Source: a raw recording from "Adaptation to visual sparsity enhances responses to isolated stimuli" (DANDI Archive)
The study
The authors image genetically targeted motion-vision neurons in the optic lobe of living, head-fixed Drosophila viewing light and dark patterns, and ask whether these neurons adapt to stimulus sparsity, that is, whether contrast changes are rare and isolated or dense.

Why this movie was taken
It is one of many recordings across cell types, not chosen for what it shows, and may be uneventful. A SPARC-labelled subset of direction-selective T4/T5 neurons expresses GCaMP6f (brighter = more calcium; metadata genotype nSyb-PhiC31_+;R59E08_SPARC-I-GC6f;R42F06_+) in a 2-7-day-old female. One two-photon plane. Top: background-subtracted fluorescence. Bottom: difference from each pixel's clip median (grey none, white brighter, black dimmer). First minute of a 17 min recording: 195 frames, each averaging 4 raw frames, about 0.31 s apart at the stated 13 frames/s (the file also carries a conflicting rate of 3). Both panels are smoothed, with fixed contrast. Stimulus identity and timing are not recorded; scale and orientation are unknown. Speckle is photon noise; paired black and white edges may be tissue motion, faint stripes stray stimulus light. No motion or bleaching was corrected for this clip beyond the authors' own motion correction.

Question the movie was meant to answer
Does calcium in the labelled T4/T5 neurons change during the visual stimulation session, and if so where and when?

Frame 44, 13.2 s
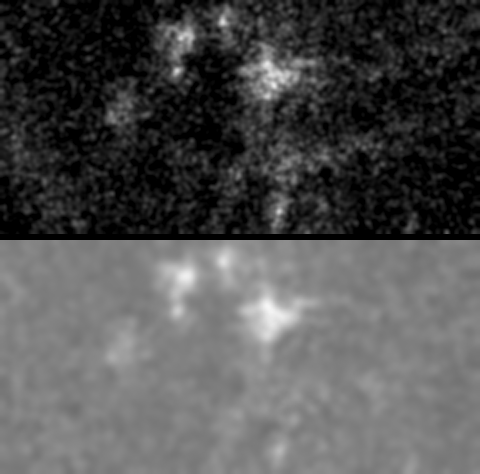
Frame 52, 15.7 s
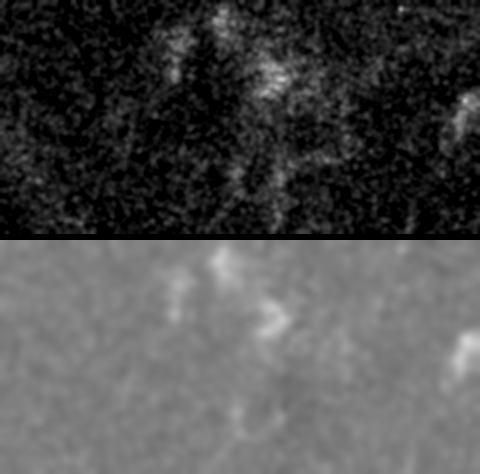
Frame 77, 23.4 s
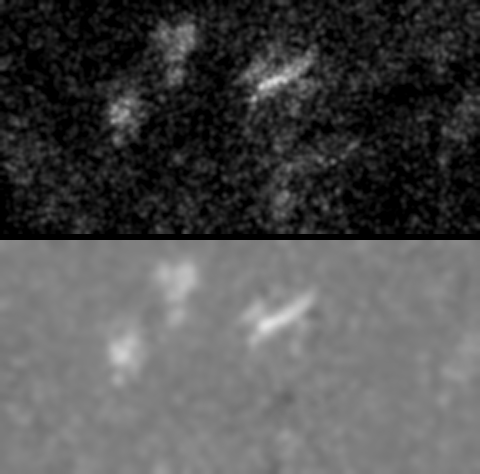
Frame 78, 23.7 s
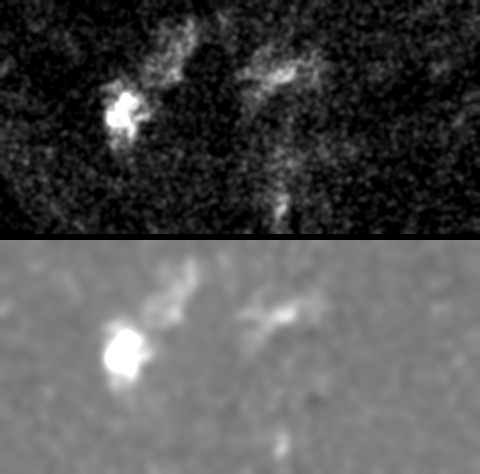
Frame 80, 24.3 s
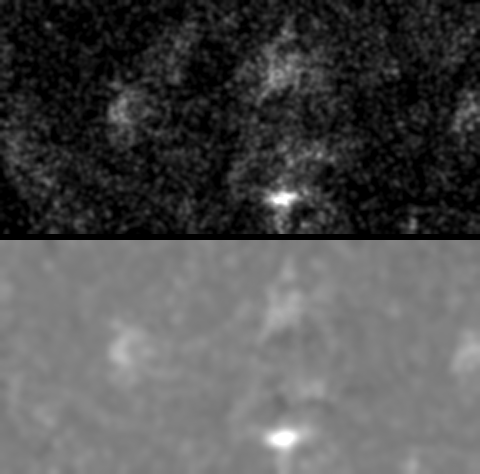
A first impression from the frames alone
Four population sweeps: two cross the field one way, then two cross it in reverse, each tied to a change in stray-light noise. Seen: at 11.4-14.2 s activity goes from the horseshoe to the upper clusters, central arbor and far-edge arbor. At 23.7-25.5 s it goes from the lower arbor to the low stalk, loop, outer side branch and a thin strand near the far edge. At 33.8-35.7 s the order reverses, from the outer patch and outer branch to the stalk, then the upper-group arbor. At 45.5-47.7 s it runs from the far-edge arbor to outer arbors, the stalk and the hooked band. The second and third sweeps each cover roughly half the field in about 1.2 s. Noise in unlabelled tissue rises with sweeps one and three and falls with two and four. Known: T4/T5 arrays are retinotopic; T4 prefers brightness increments and T5 decrements. Inference: a bright then a dark edge moved one way, then both moved back, so stimulus polarity and direction may be recoverable from a recording without stimulus metadata.

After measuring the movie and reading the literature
Edges crossing the screen sweep fly motion neurons
In one minute of film, activity crossed the imaged patch of fly motion-sensing neurons in a clear order in three of four bursts, once one way and twice the other, while leaked light apparently rose and fell, much as bright and dark edges moving across the fly's view would do.

The test that would settle this, alignment with a stimulus log, cannot be run, and one sweep failed a check. All four bursts are there, but only 3 of 4 cross the field in a clear order.

T4 and T5 cells each watch a small patch of the visual world, neighbours beside neighbours. An edge crossing the view should light them in turn. Arbor onsets run one way at 23-25.5 s (rho +0.90, n=9) and back at 33-36 s (-0.51, n=22) and 45.5-48.6 s (-0.91, n=14). These hold without tonically active arbors, and the ROI-free centroid moves the same ways (frames). The first burst, at 11-14 s, leans forward (+0.51, n=14, p 0.06), but this falls to +0.09 over the 6 arbors that are not tonically active. Its direction is therefore not shown in this movie.

Noise in inactive tissue rises, falls, rises and falls, from about 1.5 to 2.6 and back, equally at left, middle and right and without a rise in mean signal. It changes as ramps over seconds. Leaked display light is the natural source, but this is inferred. Bursts two and four share a noise sign yet run opposite ways, which full-field flashes do not explain.

The only other T4/T5 movie of the same session minute, from another fly, has four bursts at the same times; the first three are ordered as expected (including a forward first sweep, +0.54, p 0.012) and the fourth is not significant. Activity matching beats 98.5% of circular shifts; a stricter onset match beats only about 93%. A third T4/T5 fly has two opposed sweeps and one unordered event. Tm3 has two opposed straight sweeps and one without slope. Tm1 shows none in 2 movies.

Against a simple map, the few arbors shared between bursts (4-7 per pair) show no significant rank agreement or reversal. Half of the responders (17 of 34) join one burst only. That would suit polarity- and direction-tuned subtypes, but each edge appears once, so tuning is untested.

Averaging to 0.31 s coarsens the onsets and cannot create reversing order; there is no whole-field shift. Excerpting prevents a test of repetition.

I put moving light and dark edges, one way and then back, at about 87%. ON and OFF edges are standard for these cells (PMC5582866), so the biology is known. What remains is a possible way to recover stimulus timing from noise. The source paper's text could not be opened; its abstract does not mention this.

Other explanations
1. Mixed stimulus: a luminance ramp or full-field brightening for event 1, moving edges for the others (0.05). For: event 1 is unordered without tonic ROIs. Against: the second fly is ordered in event 1 (p 0.012).
2. Full-field luminance changes with varied latency throughout (0.02): cannot explain events 2 and 4, same noise sign, opposite orders (+0.90, -0.91).
3. A bar or grating (0.03): noise stays high about 6-9 s between rise and fall, not as a narrow bar would give.
4. Spontaneous wave (0.01): second fly shares the timetable; activity r 0.40 beats 98.5% of circular shifts, although the onset-derivative test falls short (7.2%).
5. Tissue motion, display scaling or moving stray light (0.02): shift about 0; noise step is spatially uniform, not a travelling band; signal follows arbors.
Raw-data handling: averaging 4 frames (0.31 s) coarsens onsets to 7-10 steps per event and smoothing spreads arbors, but neither makes order that reverses. Background subtraction removes mean stray light and leaves its noise. One-minute excerpting limits each edge to one showing.

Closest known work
Nearest: PMC5582866 (opened, passages): T4 and T5 stimulated with ON and OFF edges, direction selectivity about 0.8; optic lobe described as columnar and retinotopic. Same stimulus class and cells; it reports tuning, not wave order or stimulus recovery from noise. Left as new: only the reading of stimulus polarity and timing from residual noise plus recruitment order.
PMC5047565 (opened, passages): T4/T5 terminals (R42F06 line) as a topographic direction map with GCaMP5; gratings, no timing sweep in the passages read.
PMC13211874 (opened, passages): ON and OFF edges in eight directions (shown to C2/C3) and T4/T5 responses after C2/C3 silencing; different question.
PMC8371135 (opened, passages): receptive fields mapped with ON/OFF bars and aligned across neurons.
PMC6917495 and PMC7069908 (titles/openings only): background on T4/T5 motion detection.

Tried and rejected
Went against the reading: sweep 1 order lost without tonic ROIs (p 0.87) and at thresholds 40-60 (p 0.39); event 3 p 0.14 and 0.07 at those thresholds; shared-ROI rank tests (4-7 ROIs) give no significant agreement or reversal in any pair (1v3 -0.44, 1v4 -0.56, 2v3 -0.27, 2v4 0.0, 1v2 -0.29, 3v4 +0.86); second fly's event 4 p 0.17 and onset-derivative match 7.2%; rec_16123853 third event p 0.34 (plane 0.15); Tm3 third event no slope (p 0.26); Tm1 0 of 2; 2 of 38 detections in each early null window. No correction for multiple tests. First script failed on panel size. Noise in the Tm3 movie follows its own signal, so noise polarity was not read there. Checked and passed: noise in stricter masks and three regions, motion, saturation. Not run, because impossible here: stimulus-log alignment and 17-minute repetition.

